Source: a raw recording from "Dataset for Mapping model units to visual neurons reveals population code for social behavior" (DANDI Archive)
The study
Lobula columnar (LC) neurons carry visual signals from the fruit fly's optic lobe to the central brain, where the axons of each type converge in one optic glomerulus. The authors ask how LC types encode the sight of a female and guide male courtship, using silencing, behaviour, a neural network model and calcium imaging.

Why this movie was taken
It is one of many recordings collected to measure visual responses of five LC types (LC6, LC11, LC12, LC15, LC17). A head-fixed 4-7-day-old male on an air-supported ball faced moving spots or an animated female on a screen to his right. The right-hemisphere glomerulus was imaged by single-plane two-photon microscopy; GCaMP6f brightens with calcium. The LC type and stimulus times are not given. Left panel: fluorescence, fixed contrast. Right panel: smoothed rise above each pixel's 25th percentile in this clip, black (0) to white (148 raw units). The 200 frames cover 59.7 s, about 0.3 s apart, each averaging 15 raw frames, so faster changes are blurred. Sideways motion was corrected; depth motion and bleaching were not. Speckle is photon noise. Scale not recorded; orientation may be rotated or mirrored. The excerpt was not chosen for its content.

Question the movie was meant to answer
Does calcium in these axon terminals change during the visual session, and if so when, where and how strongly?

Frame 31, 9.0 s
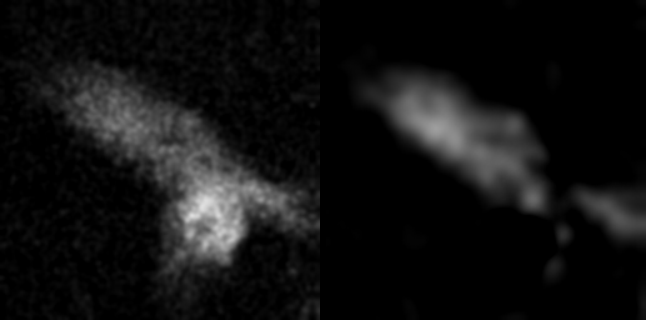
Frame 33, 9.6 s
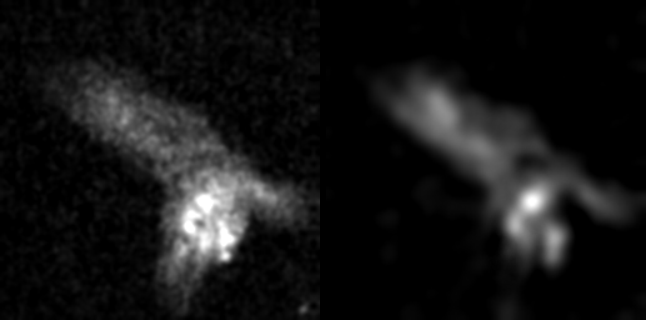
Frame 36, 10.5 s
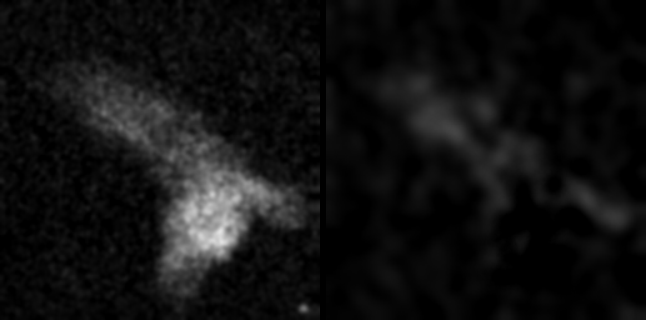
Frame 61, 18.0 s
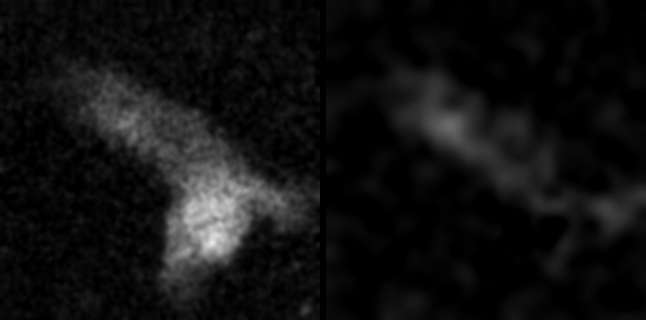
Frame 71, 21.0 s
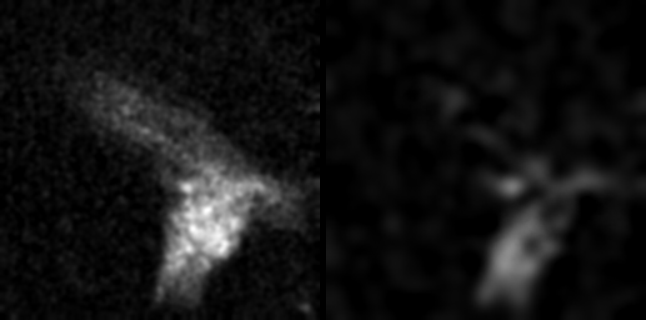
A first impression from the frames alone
Two gradual background dips with abrupt recovery coincide with core brightening. Seen: the rise map outside the tissue is uniformly black at 9.0, 9.6 and 52.8 s, unlike the mottled background of other frames; the notes time the dips at about 8.4-9.9 and 51.6-53.4 s. The core brightens in both, strongly at 9.6 s and most broadly at 52.2 s. Inference: less stray screen light as a dark object grows and then vanishes would give this ramp and abrupt end, so the background may serve as a hidden stimulus clock. If the lost light also lowers tissue pixels, the true core rises are underestimated.

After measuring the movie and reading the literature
Projector glow leaking into images marks dark spots
Some light from the screen shown to the fly probably leaks into the brain images, so the empty background darkens for up to about two seconds when, most likely, a large dark spot grows on the screen, and the visual nerve endings brighten during many but not all of those moments.

The decisive test, comparing the dips with a stimulus log, could not be run. What follows is therefore a confirmed signal with an inferred cause.

The main movie's empty background drops exactly twice in 60 s, from 5.5 raw units to -2.3 (frames 30-33) and -3.9 (frames 174-178), across the whole field. In both, onset is slower than recovery. Averaging and the display floor blur and truncate the dips but cannot create them; the complete blackness of the rise panel is partly display.

Comparable dips occur in 4 of 5 other movies, making 9 events in 5 of 6 recordings; rec_16055765 has none. Onset is slower than recovery in 9 of 9, though barely in two. Dim tissue edges lose light too in 9 of 9, and noise falls in 7 of 7 dips where clipping allows a measurement, while a synthetic offset leaves noise unchanged. The core can brighten meanwhile, which excludes a laser drop. Fewer stray photons is the best account, although noise evidence in the first main dip alone is weak.

The projector is the likely source. The paper used black spots on grey, growing to 90 or 180 degrees, in 2-s sequences. Two dips fit the 80-degree-per-second spot, each close to 2 s, but a box fits nearly as well. The first main dip does not identify a speed by shape; rec_16055796 fits no spot better than a box; two gradual deep dips are slower than the printed looms; spacing was not reconciled. Naming individual stimuli is thus tentative.

The terminals often respond. Core rises reach the 95th percentile in 5 of 9 dips after adding lost light, 3 of 9 without. Pooled outside the main movie the rise beats shuffles uncorrected (p = 0.0006). In the main movie they are 23% and 16%, but the first overlaps tissue motion, and 5 of 7 large core peaks lie outside dips. The reader's claim of broadest brightening at 52.2 s fails. Its point about underestimation, 6-11 units in the main movie, holds if the pedestal covers the core as it covers the edges.

Responses to expanding dark spots are the source paper's own subject, and stimulus light contaminating two-photon images is known: PMC7515906 is nearest. What is left is local and practical: these archived recordings carry a rough trace of large screen events, and a baseline region far from tissue could inherit it. I saw no mention of this in the passages read, though one text search failed. This is an explained artefact accompanied by expected responses.

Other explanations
Laser-power drop: predicts tissue falling in proportion. Background falls while the core rises in most dips; in rec_16055798 frames 35-41 the background is clipped to the floor while the core is about 25% up uncorrected. Under 2%.
Detector or amplifier offset: predicts unchanged noise. Noise falls in 7 of 7 measurable dips, and a synthetic offset does not reproduce this; weakest in main dip 1. About 3%.
Motion-correction padding or depth motion: the drop is field-wide away from the edges, and main-movie motion episodes at frames 7-13 and 110-112 have no dip. Under 2% for the dips, but motion does contribute to tissue brightness in dip 1.
Leak light from a screen event other than a growing spot (whole-screen dimming): shares the leak; not excluded for box-like dips, poorer for main dip 1 (box 0.925 against 0.97). About 8%, and this counts as leaking stimulus light.
Chance coincidence of core rises: unlikely pooled (p = 0.0006), possible for any single dip, and two main-movie events are few.

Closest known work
Nearest: PMC7515906 (opened, passages): says stimulus light within the detector's range makes an artefact in two-photon images of Drosophila and filters it out. Same cause. Left as new: only that these archived recordings carry it, in 9 stimulus-like dips over 5 of 6 movies.
PMC7899518 (opened, passages): removes stray light from multiphoton data, naming visual stimulation as a setting; bench demonstration, no stimulus clock.
PMC5293491 (opened, passages): LC6 and LC16 prefer dark looming discs to luminance-matched dimming; stimulus emission overlapping GCaMP was reduced. Similar responses, no leak signal.
PMC11136655 (opened): source; the spots and LC responses, no leak in the passages read.
PMC7744102 (abstract only): LC6 looming responses.

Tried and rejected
Laser drop, offset and edge padding. An earlier variance-against-mean fit over all frames (r 0.49-0.89) came from a censored model and included movie rec_16055765 without dips; it is replaced by the clipping-free measure, and its zero-light levels (-11 to -33) were inconsistent and unused. A search for the 10-s female repeat found nothing but had no positive control. The fit to a minor 45-s dip in rec_16055796 crashed. Loom fits did not recover printed r/v values; fast looms cannot be told apart at 0.3 s per frame. The light correction assumes the full pedestal lies over the core; it raises the count of strong core responses from 3 to 5 of 9.
Processing: one constant background subtraction per clip, 15-frame averaging and rigid shifts cannot make a field-wide multi-frame drop; averaging blurs onset and recovery, the contrast floor truncates depth, and the rise map exaggerates blackness. Raw files were not examined.

